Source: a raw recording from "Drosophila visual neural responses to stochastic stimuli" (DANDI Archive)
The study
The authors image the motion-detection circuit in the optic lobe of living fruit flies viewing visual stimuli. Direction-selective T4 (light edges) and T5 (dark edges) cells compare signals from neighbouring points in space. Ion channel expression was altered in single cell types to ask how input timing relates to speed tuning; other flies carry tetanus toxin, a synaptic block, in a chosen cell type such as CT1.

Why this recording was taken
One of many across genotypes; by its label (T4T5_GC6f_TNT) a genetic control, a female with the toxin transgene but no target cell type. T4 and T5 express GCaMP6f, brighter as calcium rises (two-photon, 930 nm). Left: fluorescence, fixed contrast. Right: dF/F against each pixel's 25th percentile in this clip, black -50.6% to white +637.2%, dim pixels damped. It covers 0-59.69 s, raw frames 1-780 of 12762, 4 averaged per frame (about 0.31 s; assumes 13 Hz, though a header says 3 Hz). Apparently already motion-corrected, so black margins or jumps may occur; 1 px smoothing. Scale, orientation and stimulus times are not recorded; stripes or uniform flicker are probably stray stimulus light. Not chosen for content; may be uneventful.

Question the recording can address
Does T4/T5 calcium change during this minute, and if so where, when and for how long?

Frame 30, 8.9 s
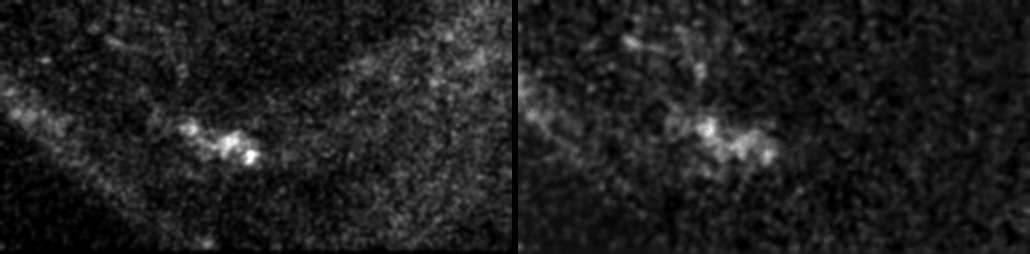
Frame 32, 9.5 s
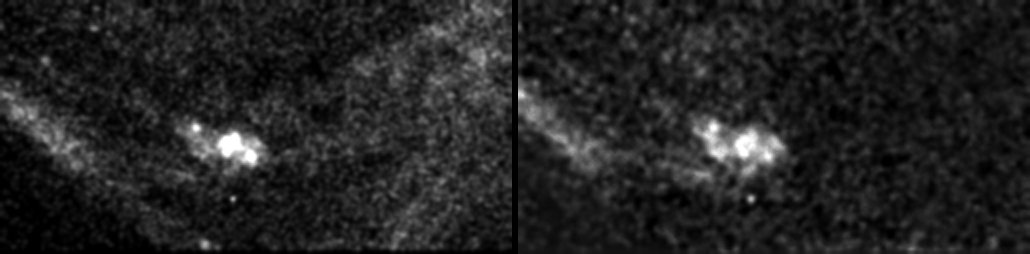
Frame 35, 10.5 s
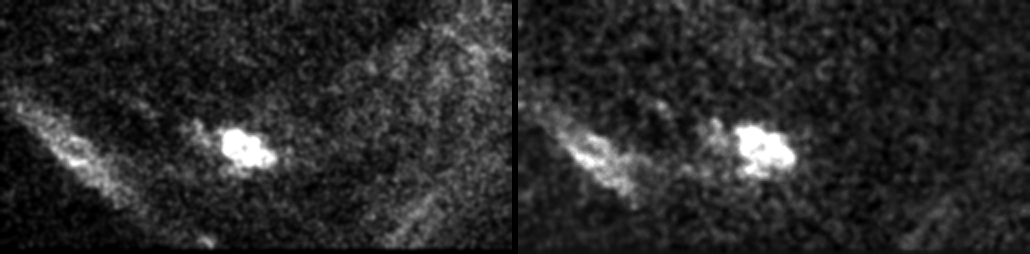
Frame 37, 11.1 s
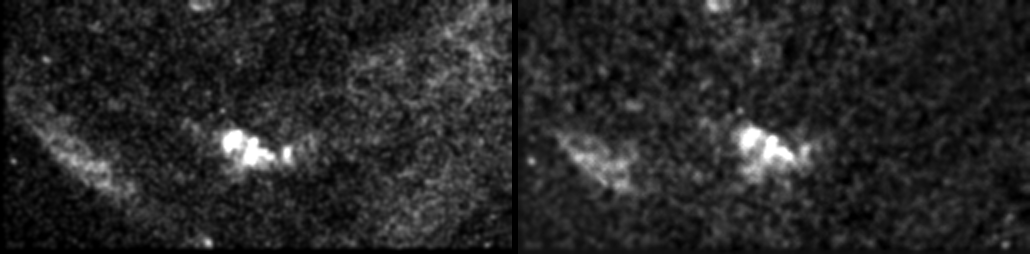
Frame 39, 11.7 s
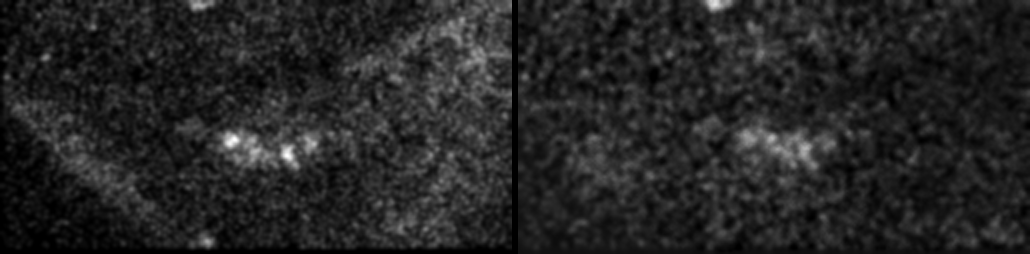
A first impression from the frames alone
Strip activity may start in the middle stretch on the second sweep instead of travelling from the near end. Seen in frames: at 8.9 s dF/F is at the strip's near end and by 10.5 to 11.1 s lies farther along. In the next response the clearest strip signal at 33.8 and 35.4 s is already in that middle stretch, and the near end becomes plain only at 35.7 to 36.3 s, although it was weakly raised at 33.5 s. Inference: the order along the retinotopic map may be reversed, or the edge may cross it at another angle. If the strip is a T4 dendritic layer, where all four direction subtypes are known to overlap, the same strip could respond to both directions while the terminals differ.

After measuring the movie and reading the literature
Second edge response lacks the usual sweep
In one fly's motion-detecting tissue, two of three responses to the brightening screen travel along a strip from its end toward the middle, while in the other most of the strip lights up nearly together, so the travel is weakened in that one trial but is not shown to reverse or to start in the middle.

The test that would decide the cause, comparison with the logged stimulus over many repeats, cannot be run. What follows is one strip in one fly with three responses.

T4 neurons, which detect moving bright edges, carry a map of visual space, so calcium should travel across their dendrite layer as an edge crosses the screen. The first reader suspected that the second response began mid-strip, and proposed a reversed order or a different edge angle.

In a kymograph corrected for drift and stray light, two of three responses travel from the near end toward the middle, at 5.35 and 4.05 frames per 100 px. In the second the half-rise is almost simultaneous, 1.03 (0.0 to 2.2). The contrast survives 18 choices of strip position, width and light correction, with the second slope positive in every one. So none of the three is reversed. Nor does the second start mid-strip: near and middle segments cross threshold together at frames 110-111 and the far ones last, at 116-118. The middle looks first because it is the strongest stretch in every response.

Some measurements count against even the flattening. The second response rises in two steps, so its slope depends on the level chosen, and without light correction a 40% reading can reach 6.0. The only other strip of the same genotype shows no flattening, though its second response is noisy.

The recording was averaged four frames at a time and is one optical plane. Averaging another twofold preserves the ordering of slopes, so averaging is unlikely to have produced the difference, but it hides lags under about 0.3 s, and structure outside the plane is unseen. The clip ends during the third response; cutting the earlier ones at a similar point keeps their slopes (5.4 and 1.05).

The likeliest cause is that the second edge took another axis or path. The terminal cluster loses its sweep too, and latency maps agree better between responses 1 and 3 than with 2. Yet largely the same terminals lit up and the stray-light ramps look alike, so another speed, a two-part stimulus or a changed animal state remain open. That the strip is T4 dendrites is inferred from its response to three of three brightenings and neither of two darkenings.

Another control fly shows a reversal: x about 347 to 98, then about 102 to 359, despite a displacement at its start. The method can therefore detect one.

The source paper could not be opened. Nearest opened is PMC8769539, which maps T4/T5 tuning in terminals with similar edges. What is left as new is one flattened, unlogged trial, so interest is low.

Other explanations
(1) Same edge path but a different speed, pause or two-part stimulus; 0.25. For: overlapping maps, alike light ramps, far end still last, two steps. Against: weak agreement of latency maps (0.52).
(2) Changed animal state, eye movement or adaptation with the same stimulus; 0.1. Unrecorded, one trial. R3 recovers the sweep, against steady bleaching or adaptation.
(3) True reversal along the strip; 0.05. Against: R2 slope zero to positive in 18 of 18 variants, latency correlation with R1 positive, same terminals. other6 shows that the method detects a reversal.
(4) Noise, or choice of rise level with a two-step response; 0.07. For: slope depends on level and on stray-light correction. Against: cross-correlation lags also flatten (0.1-0.8 vs 3.1-3.5).
(5) Drift, stray light, saturation or averaging; 0.03. Shifts at most 2.4 px, 0.025% saturated pixels; row-matched stray light gives the same.
The middle-first look is display gain: the middle has the highest dF/F in each response and becomes visible first when all parts rise together.

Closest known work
Nearest opened: PMC8769539 (passages read). Same: GCaMP6f in T4/T5, ON and OFF edges crossing the screen at 20 deg/s in pseudo-random directions, retinotopic maps. Differs: lobula-plate terminals and tuning, no trial-by-trial travel along a dendritic strip. Left as new: only that one of three unlogged responses in one fly was flattened.
PMC5582866 (passages read): four subtypes, ON/OFF edges, T4 dendrites in the proximal medulla. Tuning, not travel.
PMC7069908 (passages read): review; T4 in medulla layer 10, four subtypes per column.
PMC5047565 (passages read): diagonal motion activates regions of two cardinal directions, which could explain overlapping maps. Terminals, no sweep timing.
PMC12488493 (abstract only) and PMC13096777 (abstract only): layout of T4/T5 preferred directions; overlapping T4 dendrites.

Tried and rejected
Raw versus registered kymographs: no change. Early-step-only slope in R2: unsigned (-3.4 to 4.0; -3.0 to 4.0). 30%-of-peak middle lead in R2: depends on where the early step falls relative to the later peak. Stray-light ramp shape as a direction readout: too noisy; in cycle 2 its onset is distorted by a displacement in other6 and comes earlier in other5, so only four of six movies align closely there. Other6 fixed-line kymograph near frames 104-108 used clipped shifts, so the spot was re-tracked on unregistered frames. Cross-correlation lags could not be run for R3, which is too short. Raw 13 Hz frames and the stimulus log were unavailable.

